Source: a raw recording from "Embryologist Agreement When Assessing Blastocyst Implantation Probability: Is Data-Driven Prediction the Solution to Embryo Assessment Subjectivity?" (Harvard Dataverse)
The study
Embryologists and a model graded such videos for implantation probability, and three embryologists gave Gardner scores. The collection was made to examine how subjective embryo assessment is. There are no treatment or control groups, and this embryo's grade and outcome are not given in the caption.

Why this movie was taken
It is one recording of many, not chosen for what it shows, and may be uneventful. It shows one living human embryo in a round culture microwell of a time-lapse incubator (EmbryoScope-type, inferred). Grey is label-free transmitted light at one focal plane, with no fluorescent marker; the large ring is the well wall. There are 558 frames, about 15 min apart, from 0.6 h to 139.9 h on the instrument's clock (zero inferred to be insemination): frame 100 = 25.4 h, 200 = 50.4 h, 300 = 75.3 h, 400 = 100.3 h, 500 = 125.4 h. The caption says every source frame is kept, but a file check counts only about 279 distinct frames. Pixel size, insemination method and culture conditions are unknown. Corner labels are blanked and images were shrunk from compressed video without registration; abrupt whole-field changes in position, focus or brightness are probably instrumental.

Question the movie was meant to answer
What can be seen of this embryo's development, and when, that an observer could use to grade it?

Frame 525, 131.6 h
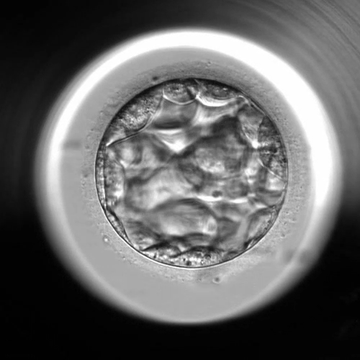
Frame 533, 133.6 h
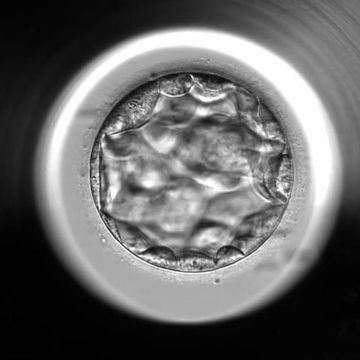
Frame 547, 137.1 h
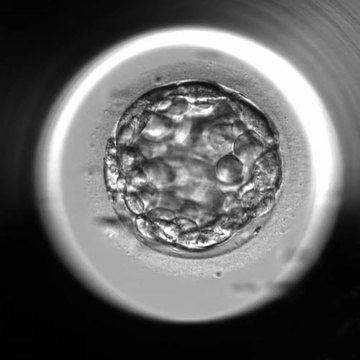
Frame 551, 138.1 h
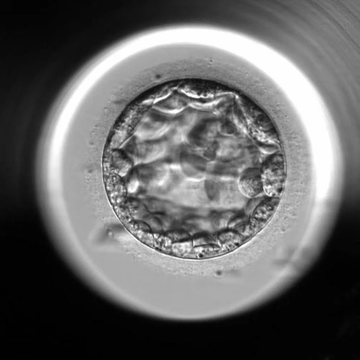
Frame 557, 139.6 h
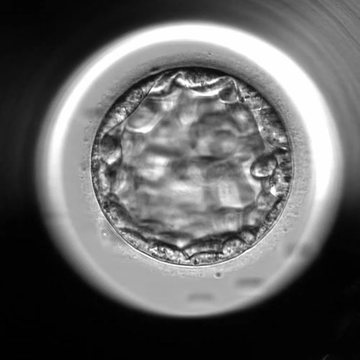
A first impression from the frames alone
The zona keeps much of its stretch after the embryo pulls away from it. Seen: at 137.1 h the trophectoderm leaves a clear gap along the lower zona, yet the zona's inner outline remains roughly a fifth wider than around the egg at 0.6 h, by contact-sheet estimate. The next expansion, to 139.6 h, is faster than the earlier one. Inference: the coat may be viscoelastic or partly irreversibly stretched, so refilling meets less resistance. Softening by embryo-derived proteases is another possibility. Earlier notes describe the zona as recoiling elastically; the retained width suggests that is only part of the story.

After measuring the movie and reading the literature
Embryo's coat stays stretched through a brief collapse
In one human embryo that briefly deflated, the surrounding coat sprang back only about half way to its egg-stage size, but the embryo was still too large to let it shrink further and began refilling within about half an hour, so lasting stretch is not shown.

What cannot be settled comes first. Lasting stretch of the zona can be judged only when nothing holds it open, and this coat was never seen unloaded. Stiffness and pressure were not measured.

The observation itself holds in this one embryo and one gap-forming collapse. The inner outline of the zona was 149 px around the egg, about 205 px at 133.6 h, and 180 px after the collapse at 137.1 h: 1.20-1.23 times the egg value, depending on edge threshold. Two specks in the outer zona, which need no edge-finding, rose from 187 to 216 px apart and fell to 202 px. Both measures leave slightly over half of the peak stretch. Part had already been lost in an earlier drop at 133.9 h, which the first reader missed.

At 137.1 h a gap opened below, over about a third of the circumference, but cells still touched the other walls and the deflated embryo spanned about 165 by 178 px by eye. That exceeds the original zona, so a return to egg size was blocked. The specks drew closer for one more frame, then held, and refilling had begun by about 137.9 h. Half is therefore an upper limit on permanent set. The free lower wall is the best evidence that something besides contact delayed recoil; slow relaxation, shell stiffness and trapped fluid were not separated.

Refilling was faster, 12 against 6-7 px/h. Yet after the earlier drop, with the coat already stretched, regrowth was 5-7 px/h. Pre-stretch alone does not predict the speed, though leakage may have slowed that episode. Outer specks followed nearly the same path relative to inner diameter as before; all later offsets were slightly negative, by 0.4-0.7 px, so minimal thinning is not excluded.

Of three other movies, one could be tested. VJKW_598 stretched its outer markers by only 1-2%, and 7-45% of that remained three hours later. Shrinkage there began two or three frames before the gap was visible. One marker matched poorly for one frame, and some marks are debris that may not move with the zona; residuals are a pixel or less. It does not repeat the half-retention, and at so small a stretch does not refute it.

Could processing have produced this? Images are single-plane, compressed and reduced. Tilt or focus change could alter apparent size by a few pixels, and the peak fit overshoots slightly at the top, but not the 31 px excess over the egg stage, seen independently in the specks.

Collapse with separation from the zona is well known (PMC10546075), as is time-dependent zona mechanics (PMC7961360). What remains new is a measured recoil in one embryo. I did not find this in print, within a limited search; the source paper was not read.

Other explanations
1. Slow reversible recoil (visco- or poroelastic), contributing: about 50%. For: shrinkage f547-548. Against: about three quarters of the f546-549 speck recoil occurred in the first interval, then it was flat. 2. Fluid expelled into the gap holding the lower wall out: about 35% as contributor. For: gap vanishes in 15-30 min. Against: fluid cannot be seen, and refilling also closes the gap. 3. Lasting plastic stretch as main cause: about 15-20%. For: half the stretch remains by two measures, and the lower wall was locally free. Against: no full unloading; VJKW recovered more than half of a far smaller stretch. 4. Protease softening: under 10%, not excluded. Against: at equal inner diameter the outer specks stay close to the first-expansion curve. In its favour: the offsets after the peak were all slightly negative (-0.65 +/- 0.52, -0.51 +/- 0.30, -0.41 +/- 0.34 px, against a first-expansion scatter of 0.33), the direction expected of slight thinning, though only about 0.2-0.3%. 5. Faster refilling from cell changes (pumping, sealing of leaks) rather than coat compliance: about 55-60%, inferred. For: after the f534 drop the coat was already pre-stretched, yet regrowth was 5.4 px/h (f534-537) and 7.4 px/h (f538-541). Against: leakage may have continued then, so compliance could still matter. 6. Drift or edge-fit artefact: unlikely; speck separation is drift-independent and agrees.

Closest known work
Nearest opened: PMC10546075 (passages read), a review of human blastocyst spontaneous collapse: usually followed by re-expansion, pooled incidence 37%, most studies requiring at least 50% of trophectoderm to separate from the zona. Same kind of event, though the main embryo's gap was only about a third of the circumference and may miss that cut-off. Left over here: how far the zona outline recoils, measured in one embryo. PMC11595650 (passages read): time-lapse zona area and thickness during expansion; no recoil measurement in the passages read. PMC7961360 (passages read): visco-hyperelastic model of immature horse zona from indentation; not a blastocyst. PMC12985992 (one passage): zona thinning by pressure and proteases. Abstracts only: PMC10136587, PMC7443135.

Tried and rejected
Low-threshold fits locked onto the outer zona boundary, and a darkest-spot tracker for the upper speck was captured by the embryo edge: discarded. Two scripts gave no output. Lower-left and left specks tracked unreliably. Speck distances at f380-400 were mis-tracked. A gap-radius readout at f547 was contaminated by grain and debris and gave about 90 px where the fitted outline gives about 91; not used. Adding focus- or plane-change correction was not possible with one focal plane.

